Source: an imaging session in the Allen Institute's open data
# While the picture stands still, interneurons in visual cortex climb

A pattern that stays on a screen should, one might think, matter less and less to the visual cortex. In this mouse most inhibitory neurons grew steadily more active the longer it stayed, above all while she ran. When the stripes turned, the population gave a brief burst, dropped for about five seconds, and then climbed for twenty seconds or more until the next turn knocked it down again. This happened even when the mouse ignored the turn and got no reward.

The climb and the burst were strongest in different cells. Upper interneurons climbed most. Deeper ones more often reported the moment of change and then kept signalling which picture it was, apparently down to where its light and dark bars lay. All of this was present early in the hour, before the mouse began to respond reliably.

## The circuit and the experiment

Cortical inhibition comes from several families of interneuron. Parvalbumin (PV) cells inhibit the cell bodies of excitatory neurons, and somatostatin (SST) cells inhibit their dendrites. Cells containing vasoactive intestinal peptide (VIP) mainly inhibit SST cells, which inhibit them in return. Neurogliaform cells spread slow inhibition over their neighbours. They and VIP cells are concentrated in the upper layers, while PV and SST cells become more common deeper down. Here all inhibitory families were labelled with the calcium indicator jGCaMP8s, so any assignment of a cell to a family is a guess.

The recording follows 491 interneurons for one hour in the primary visual cortex of an adult female mouse. They lay in eight planes, 38 to 302 µm deep (roughly layers 1 to 3), in a column 400 µm wide, and were imaged about 11 times a second. Activity is given as percent fluorescence above baseline (ΔF/F), and differences in it as points. The figures show means with standard errors.

The mouse was at the first stage of training in which water has to be earned. She stood head-fixed on a running disc, facing a static striped grating that stays on continuously at this stage (Groblewski et al., 2020). Every so often the grating turned by a right angle, and a lick within a second earned water. There were 201 such changes, 11 of them with free water. Licking too early postponed the next change, and she often did so. Gratings therefore stayed for anything from 7 to 67 seconds (median 14), which exposed behaviour of the circuit that briefly flashed stimuli would hide.

## Four in five interneurons climb under an unchanging grating

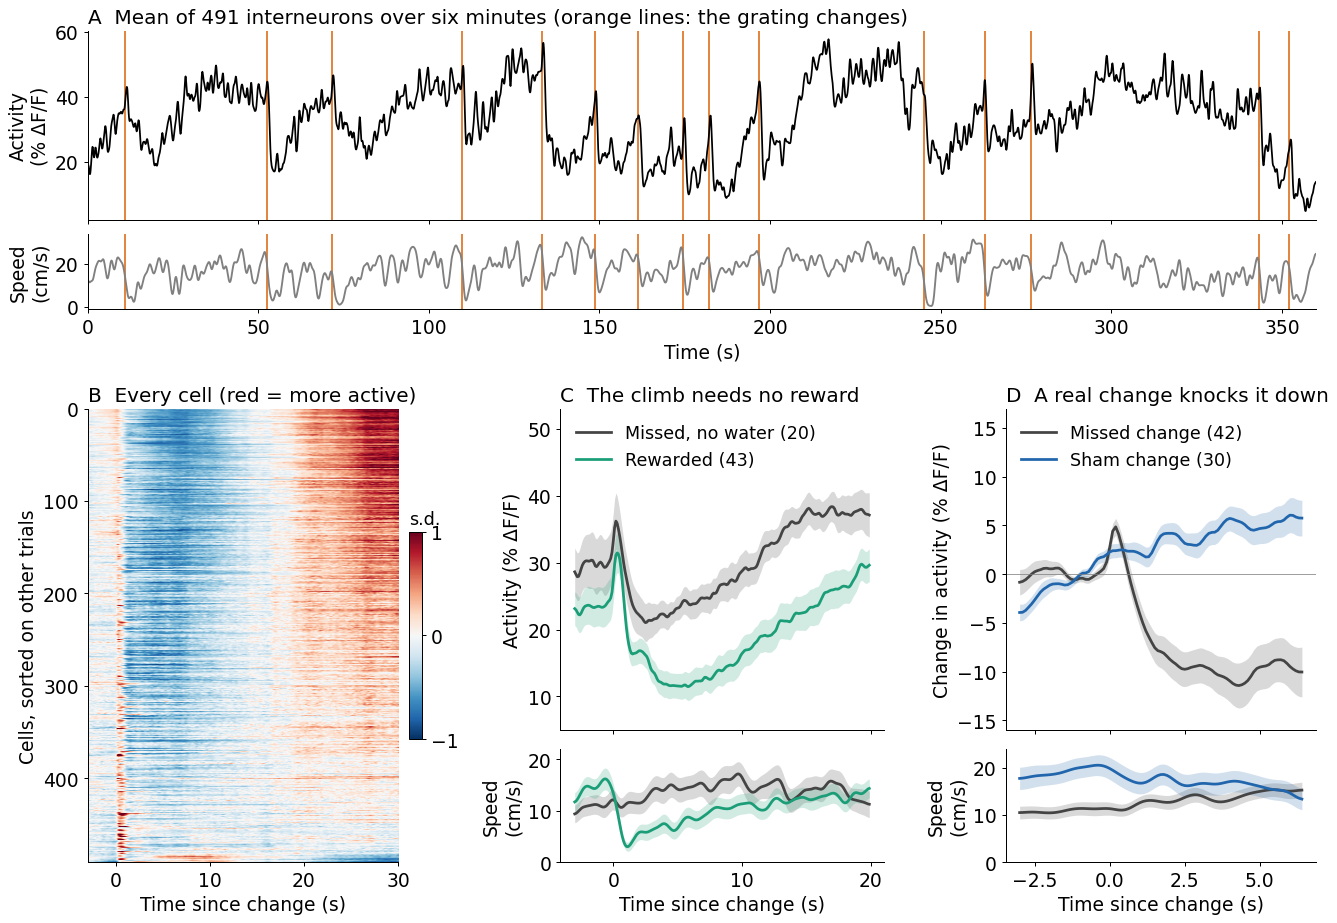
Sixty-three gratings lasted more than 20 seconds. During these, mean activity doubled, from 15.5% at 3–7 seconds after the change to 30.3% at 16–20 seconds. It rose during 57 of the 63. Of the 491 cells, 391 (80%) climbed reliably and only 14 (3%) declined. Under the longest gratings, activity was lowest at about 6 seconds and had covered half of its rise by 17 seconds. The cells did not take turns in a sequence: 97% of the climbers peaked later than 20 seconds (panel B).

The obvious dull explanation is that the mouse stops to drink and then gradually resumes running. That cannot be the main cause. The climb was 15 points after rewarded changes and 14 points after missed ones, when there was no water and mean speed fell slightly, from 14.6 to 13.5 cm/s (panel C). Behaviour does contribute. The climb was 9 points during the 17 gratings in which speed did not rise, and 10 points overall once running and licking were allowed for.

Nor is the climb just background glow from the neuropil, the mesh of fibres around the cells. The neuropil brightened too, but climbing cell bodies gained about two and a half times as much light, and 354 cells still climbed with the whole neuropil signal removed. Slow drift of the recording could not produce a rise that restarts with each grating.

Other work offers a precedent. During ten seconds of a high-contrast drifting grating, VIP and PV cells tend to grow more active while most SST cells fade (Heintz et al., 2022). The present session shows a similar rise in a motionless scene, lasting up to half a minute. It may be a recovery from inhibition, with a new image suppressing these cells and the suppression slowly wearing off.

## A change knocks the climb down, even when the mouse ignores it

The fall was much quicker than the rise. When a grating more than 15 seconds old was replaced and the mouse missed the change, activity fell by 10 points, half of that within about 1.2 seconds (42 changes, panel D). Her speed rose slightly over the same period. The fall was just as large in the 18 cases with no lick for six seconds afterwards. On answered changes, when she also stopped to drink, it was 21 points.

The trigger was visual. At 30 sham changes, moments when the task scheduled a trial but left the screen alone, activity carried on rising by 5 points, even in the seven under equally old gratings. It also kept rising through 399 bouts of unrewarded licking. A missed change that replaced a young grating, less than 9 seconds old, lowered activity by only 2 points. The new image seems to push the cells back towards a common low level.

Two results limit the interpretation. If the climb reflected lasting fatigue of inputs tuned to one image, that image should suppress the cells less when it soon returns. No such effect was seen: a grating that came back within 12 seconds left the same activity as its counterpart of the same orientation, give or take about 3 points. Any image-specific fatigue is therefore small, recovers fast or is shared by the two. And if the climb reflected readiness to respond, high activity should precede success. Among the strongest climbers it did not, once speed and time in the session were allowed for.

## Running enlarges the climb, most of all in upper cells

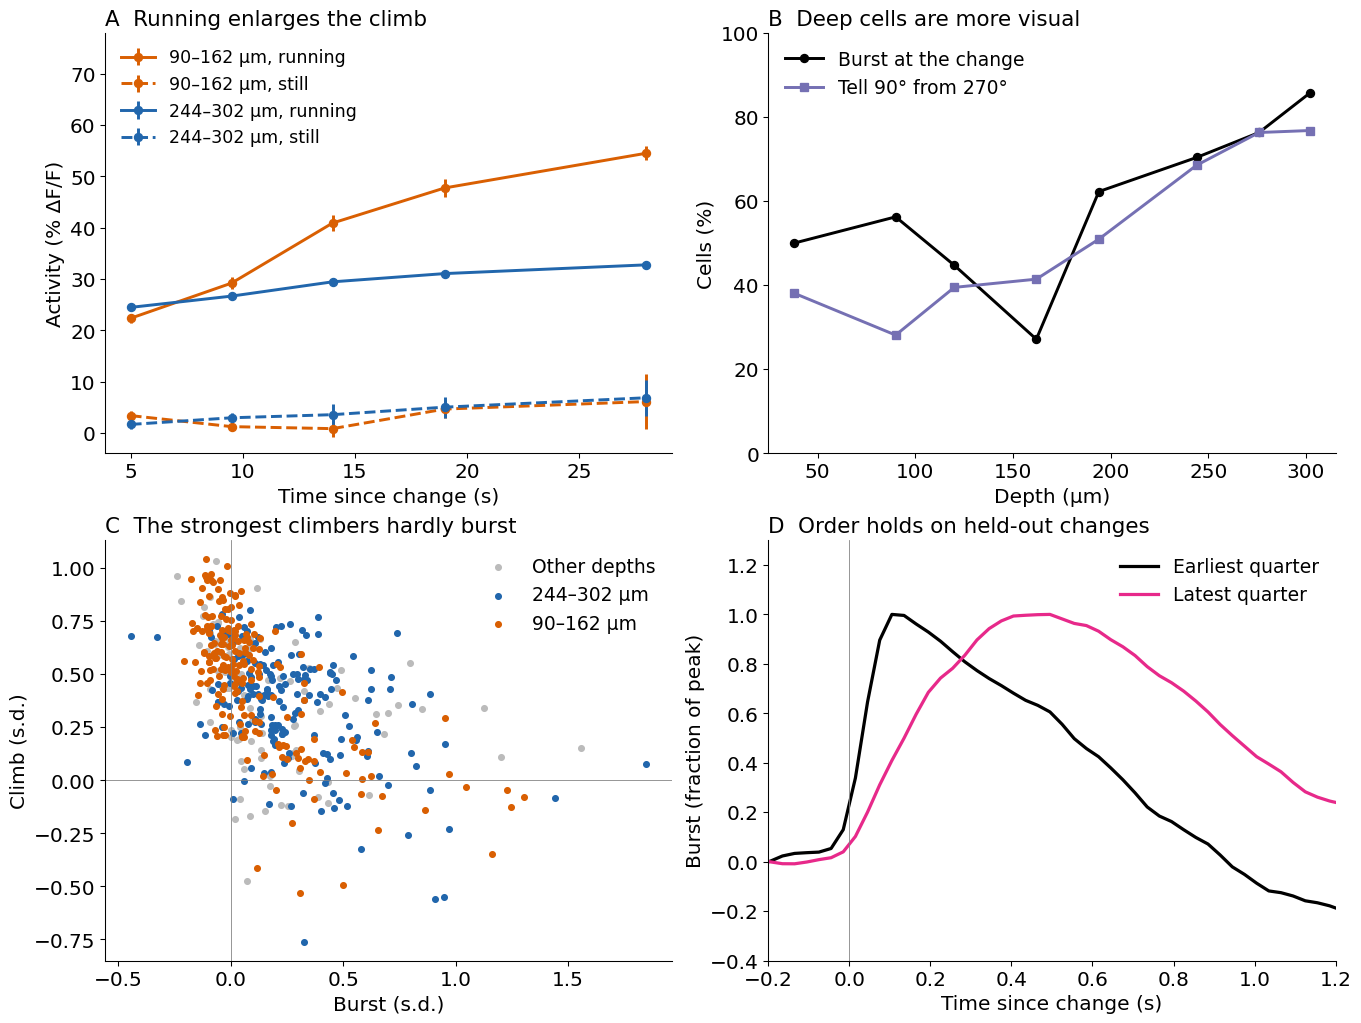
Running raised the activity of 471 cells (96%) and lowered that of two, in line with the known activation of PV, SST and VIP cells during locomotion (Pakan et al., 2016). Less expected was how strongly running and the age of the image interacted. While the mouse ran at a matched speed of about 22 cm/s, mean activity was 24% under a young grating and 43% under one older than 16 seconds. During sustained rest, the values were 3% and 7%, although only 15 old gratings were seen that way. Brief pauses gave values in between. Running thus appears to multiply the effect of time, though calcium signals could miss a climb in weak firing at rest.

Depth mattered as well (panel A). During running, the 210 cells at 90–162 µm went from 22% to 51%. The 186 cells at 244–302 µm started from a similar level, about 25%, and reached only 32%. The upper climb was nearly four times larger, or about twice as large without any correction for neuropil. The deep cells were not simply unresponsive, for running itself raised them at least as much.

The strong upper climbers resemble VIP cells. These are known to be driven by locomotion and to favour weak stimuli, in opposition to SST cells (Millman et al., 2020). In mice trained further on this task, they are suppressed by familiar images and ramp up in the gaps between them (Garrett et al., 2020). But VIP cells are too few to supply all the climbers, and cells at 38 µm, in layer 1, also went from 25% to 48%. That layer is dominated by neurogliaform cells, which there also follow locomotion and favour low contrast (Huang et al., 2024, preprint).

A plausible guess is that running supplies a steady excitatory drive, a fresh grating recruits inhibition that holds it in check, and a stale grating acts more and more like a blank screen. Climbing VIP cells could release excitatory cells from inhibition, so more interneuron activity need not mean a quieter cortex.

## The cells that climb least announce the change most strongly

In the first half second after a change, 287 cells (58%) gave a burst and 65 (13%) dipped. The neuropil burst too, but 43% of cells still did so with its whole signal removed. Most of the bursting cells, 218, responded to turns in both directions. The population was back at its earlier level after about 0.7 seconds, on its way down. Bursts occurred in 77% of the deep cells and 42% of the upper ones (panel B).

The more a cell burst, the less it climbed (rank correlation −0.60, measured on separate trials; panel C). The relation had the same sign within every plane, so it is more than a difference between depths. Only 27% of the quarter of cells that climbed most gave a burst, against 88% of the quarter that climbed least. All 14 cells that declined under a standing grating were bursters. About two thirds of the bursters also climbed, so these are the ends of a continuum.

The burst also had an internal order. The 172 most reliable cells reached half their peak at a median of about 70 ms, uncertain by tens of milliseconds. Their order repeated across independent sets of changes (rank correlation 0.74). The earliest quarter led the latest by about 100 ms, and the two groups peaked at roughly 0.1 and 0.5 seconds (panel D). Cells at 194–276 µm were quickest, at about 55 ms, but there was no steady progression with depth.

Early, brief responses would suit PV cells driven by feedforward input. Later ones would suit SST cells, whose excitatory synapses strengthen during sustained firing. The bursting cells are natural candidates for the inhibition that knocks the climbers down, but their connections were not measured, and indicator kinetics may also differ between cells.

## Interneurons keep signalling where the bars lie

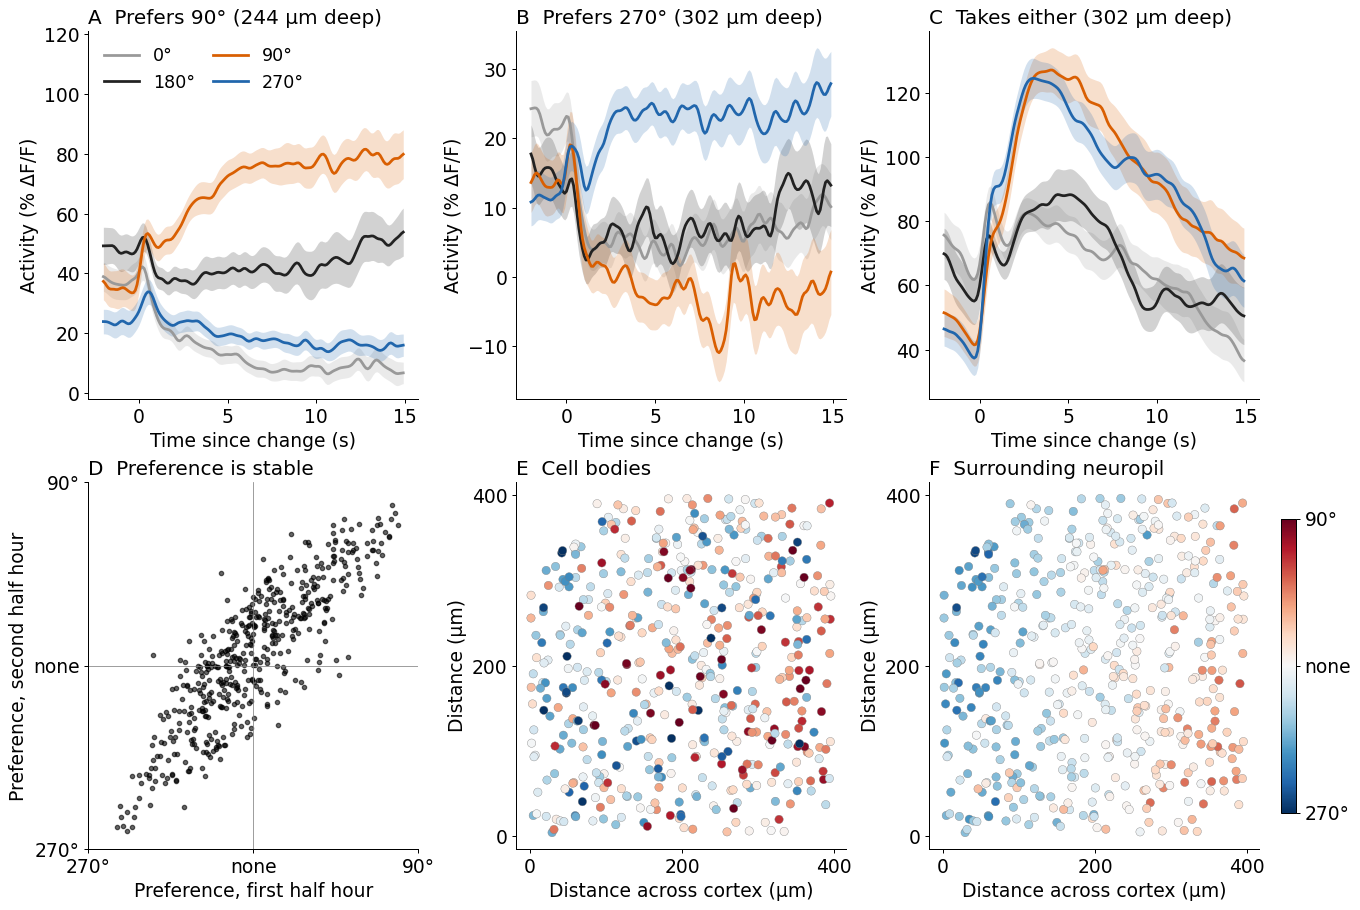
Four gratings were shown, labelled 0°, 90°, 180° and 270°. A half turn leaves the orientation of stripes unchanged. Given the published design of the stimulus, with a black–white edge at the centre of the screen, it should simply swap the light and dark bars. A cell that cares only about orientation would treat 90° and 270° alike, as the cell in panel C does.

Many did not. At 3–7 seconds after the change, with running allowed for, 258 cells (53%) distinguished 90° from 270°. That is as many as distinguished the two orientations (247, or 50%). The differences were large: among the selective cells, median activity was 23% for the preferred grating and 8% for the other. Panels A and B show two of the clearest cases. The preferences were evenly split, 134 cells against 124, so an overall difference in brightness or arousal cannot explain them. Selectivity was twice as common in deep cells (74%) as in upper ones (37%). Even so, 80 upper cells together identified the grating nearly as well as 80 deep ones (86% against 91% correct).

The signal outlasted the burst by a long way. The population pattern at 3–7 seconds, learned from other trials, still identified which of the four gratings was present in 60 of 63 cases at 20 seconds, and in 27 of 32 at 30 seconds. It was also stable over the hour. Preferences for 90° or 270° in the two halves correlated at 0.86 (panel D), and 187 of the 193 cells that were selective in the first half kept the same preference. The pattern from the first 20 minutes identified gratings in the last 20 with 95% accuracy, despite a great change in behaviour.

Interneurons are often described as pooling their neighbours so broadly that stimulus detail is lost. These cells kept a good deal of it, probably because their inputs are unevenly balanced between pathways signalling light and dark at one place in the visual field. The other pair of gratings, 0° and 180°, was told apart by only 125 cells (25%). If those stripes were the vertical ones, sideways eye movements may have scrambled their position. Or this patch may have viewed a more informative part of one pattern.

## The bars leave a gradient across the cortex

The preference for 90° or 270° was not scattered entirely at random (panels E and F). Among selective cells, the share preferring 90° rose from 31% in one third of the field to 49% in the middle and 73% in the far third. Preference correlated with position at 0.29 in cell bodies and at 0.75 in the neuropil, which averages over many inhibitory fibres. Both gradients appeared separately in each half of the hour, and the cellular one survived full removal of the neuropil signal (0.25).

Neighbouring points in visual cortex view neighbouring points on the screen. The simplest reading is that one side of the imaged patch looked mainly at a light bar and the other at a dark one, so that inhibition carried a coarse, standing imprint of the stripes. Patches of cortex that favour light or dark, which are known in mice (Tring et al., 2022), could also contribute. Receptive fields were not mapped, so these accounts cannot be separated. The order was loose: opposite preferences often sat side by side, cell bodies in the deepest plane did not follow the gradient, and cell bodies showed none for 0° against 180°.

## The cortex registered changes before the mouse used them

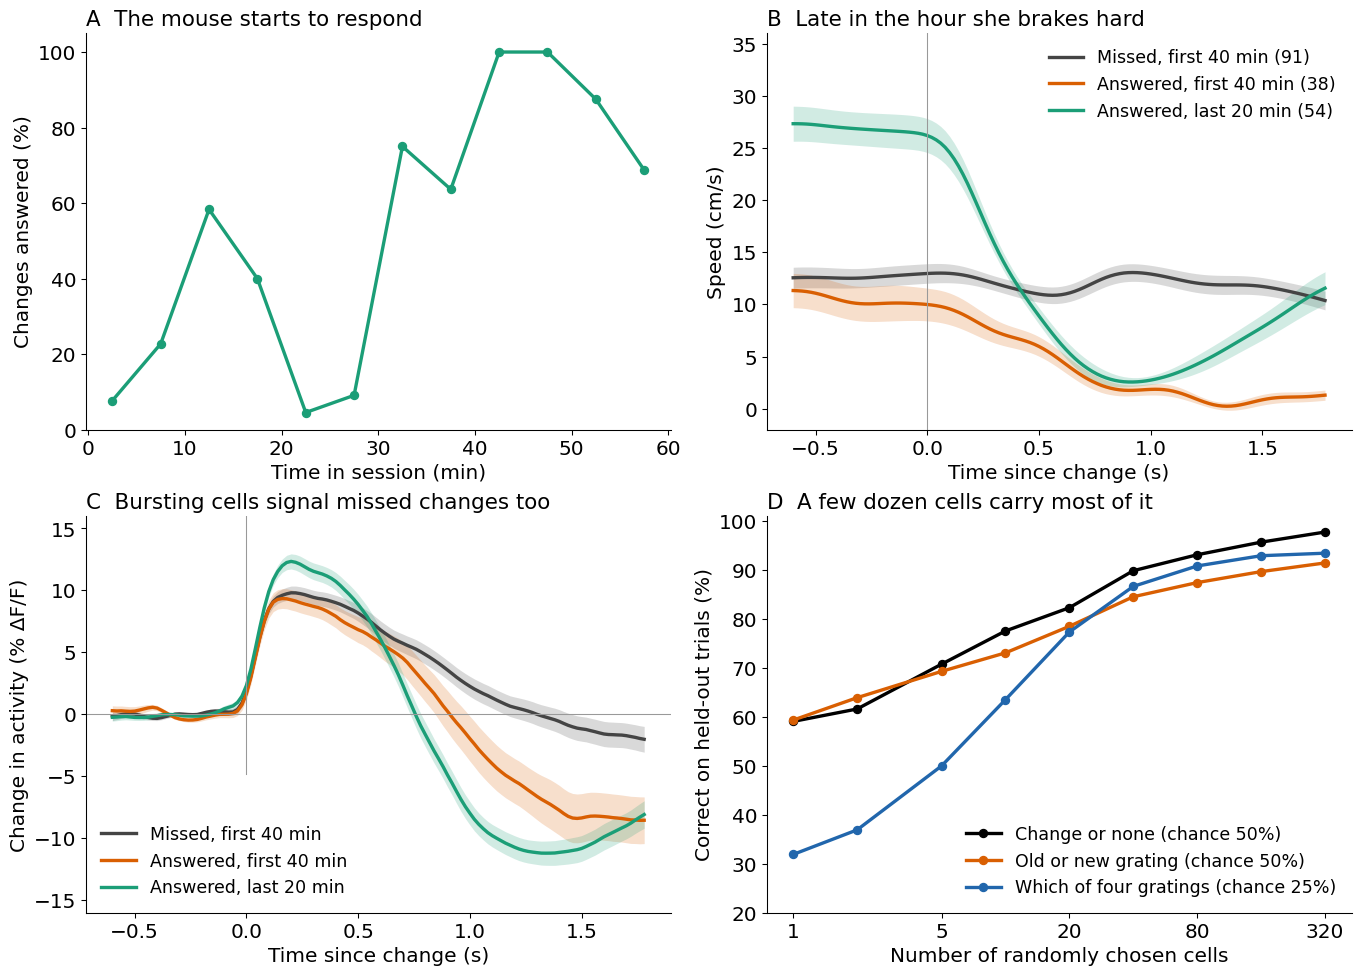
The mouse's behaviour altered markedly within the hour. In the first 30 minutes she answered 22 of 106 changes (21%). In the last 20 she answered 54 of 61 (89%), braking from 27 cm/s almost to a halt and licking at a median of 0.45 seconds. Some of the gain was plain eagerness, since licks to sham changes also rose, from 0 of 13 to 7 of 13. She nonetheless ended up answering real changes more often than shams. One session cannot say whether this was learning or a change in engagement.

The interneurons had the information all along. Their first 0.3 seconds of activity revealed 95 of the 98 missed changes, with false detections at 2.5% of unchanged moments. In the first 40 minutes the bursting cells rose by about 9 points on answered and missed changes alike (panel C, which omits cells at the imaged field's edge, where brain movement during braking and licking mimics activity). The start of the burst could not predict the outcome in that period (49% correct). Activity before the change did somewhat better, at 68%, but so did her recent running and licking, so it probably tracked her state.

In the last 20 minutes the burst on answered changes grew to 11 points. This looks like an effect of learning, but the mouse was by then running more than twice as fast. On her seven late misses she was mostly standing still and the burst was only 5 points. With speed and time allowed for, answered and missed changes gave bursts of indistinguishable size. The early failures most likely arose downstream, in motivation or in linking an available visual signal to a lick.

Few cells were needed to read these signals (panel D). On held-out trials, 20 randomly chosen interneurons detected a change with 82% accuracy, told an old grating from a new one with 78%, and named which of the four was present with 77%. Eighty cells reached 93%, 87% and 91%. Running and licking alone gave only 60% for the grating's age and 27%, about chance, for its identity.

Reward excited few cells. Away from the field's edge, about a dozen (3%) were specially active after rewarded changes, and ten of those also rose, more weakly, around unrewarded licks. They may follow the act of braking and licking rather than the water.

## What this session leaves open

In this one column of one mouse, interneurons carried a fast signal that the scene had changed, a lasting signal of what it contained, and a slow signal of how long it had stood, greatly enlarged by running. The slow signal is the least understood. Pupil size and eye position were not available, so a shift in arousal or gaze after each change, invisible in running and licking, remains a possible cause. Excitatory cells were not recorded, so its effect on cortical output is unknown. The account offered here makes a testable prediction: the strong upper climbers should prove to be mostly VIP or neurogliaform cells, and they should stay near the top of their climb when the mouse runs in front of a blank screen.

